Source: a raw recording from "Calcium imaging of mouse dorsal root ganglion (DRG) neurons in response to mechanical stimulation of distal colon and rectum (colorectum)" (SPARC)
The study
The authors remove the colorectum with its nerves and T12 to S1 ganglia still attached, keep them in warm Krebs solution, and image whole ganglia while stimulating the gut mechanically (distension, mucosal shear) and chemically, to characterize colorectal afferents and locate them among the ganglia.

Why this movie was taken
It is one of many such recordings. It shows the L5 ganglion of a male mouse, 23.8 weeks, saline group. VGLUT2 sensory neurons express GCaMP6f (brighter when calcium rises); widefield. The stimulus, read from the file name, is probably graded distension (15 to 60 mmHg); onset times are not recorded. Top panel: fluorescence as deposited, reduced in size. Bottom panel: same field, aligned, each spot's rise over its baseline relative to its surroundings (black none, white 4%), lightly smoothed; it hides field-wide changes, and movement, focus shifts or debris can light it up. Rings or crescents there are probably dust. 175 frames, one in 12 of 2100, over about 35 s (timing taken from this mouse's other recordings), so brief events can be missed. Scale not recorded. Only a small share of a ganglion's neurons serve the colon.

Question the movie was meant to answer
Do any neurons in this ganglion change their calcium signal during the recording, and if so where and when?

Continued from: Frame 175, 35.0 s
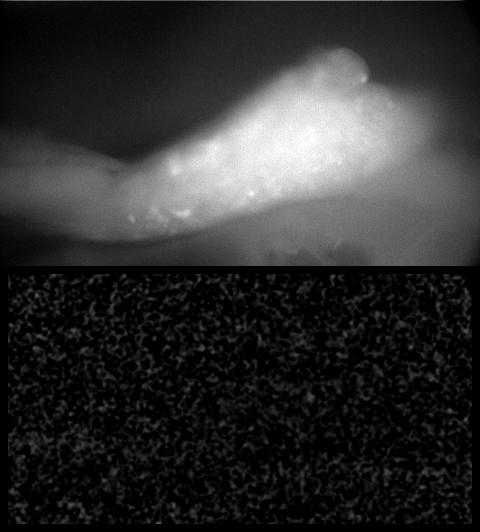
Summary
Sensory neurons in this L5 ganglion carry signals from peripheral tissue to the spinal cord. Spikes that invade a soma admit calcium, which brightens GCaMP6f until pumps, stores and buffers clear it. Most of the ganglion stayed at rest for 35 s, and all the convincing activity came from a few somata in its wider half.

One neuron began with raised calcium and had lost about two thirds of it by 4.6 s. The lobe-base neuron fired three trains, beginning near 1.4, 11.8 and 27.4 s, each clearing over a few seconds. The middle neuron gave small rises at 14.1, 15.3 and 16.5 s, a brief event near 19.3 s, then held calcium up from about 22.8 to 34 s, which implies repeated spiking. All its events share one position, well away from the first neuron. Weaker signals, probably other cells, came beside the first neuron (0 to 4.5 s), in an adjoining pair (10.5 to 12.3 s, one also at 5.8 s) and toward the upper border (25.7 to 29.4 s).

The whole field, empty bath included, switches between two brightness levels, and the haze along the nerve is part of this. It is dim at about 7.0 to 11.5, 13.7 to 18.1, 19.7 to 24.8 and 26.4 to 31.2 s. Tissue shift or blur would not produce it.

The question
Largely answered. Yes, some neurons change their calcium signal, and the movie shows where and when. The strongest cases are the lobe-base neuron (2.0 to 3.6, 13.1 to 15.1 and 28 to 30.6 s), the middle neuron (19.3 s, then 23.2 to 33.4 s) and the first neuron (0 to 4 s), whose onset precedes the recording. The 27.6 s frame shows the first two together with a softer third cell. The weak signals are only probable.

Whether distension caused any of this can be judged only indirectly. The four dim periods probably mark the pressure steps: a second distension recording of this ganglion has the same four, its shear recordings have a single one of about 22 s, and a closely related study used four 5 s steps (PMC6513768). On that reading, two neurons were active before the first step, and no neuron started with every step or grew with pressure. Most of this activity therefore looks independent of distension, which suits L5: that study found only 0.9% of lumbosacral colorectal afferents there. Sampling one frame in 12 and overlapping fluorescence could hide brief or deep responses.

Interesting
1. The lobe-base neuron bursts repeatedly, at intervals of about 10.5 and 15.5 s, starting before the first probable step, in a pause, and within the last step. Spontaneous firing, perhaps provoked by dissection, is the simplest cause; colon contractions are possible, though the related study's bath held nifedipine and indomethacin, which should damp them. I am confident of the bursts, not of the cause. Blocking or cutting the nerve between gut and ganglion would separate these.

2. The middle neuron moves from small separate rises to calcium held up for about 11 s, through the third and fourth probable steps, the pause between them and some two seconds after. A slowly building afferent response could do this; so could intrinsic firing. Sustained activity is fairly certain, its drive is not. Repeated pressure holds, full-rate imaging and soma recording would test both.

3. The light level seems to carry the stimulus timing that the record lacks. I am confident that it is not calcium or movement, and fairly confident that it follows the stimulus; its source is unknown. Logging valve commands with the camera frames would settle it, and would let every recording of this series be aligned to pressure.

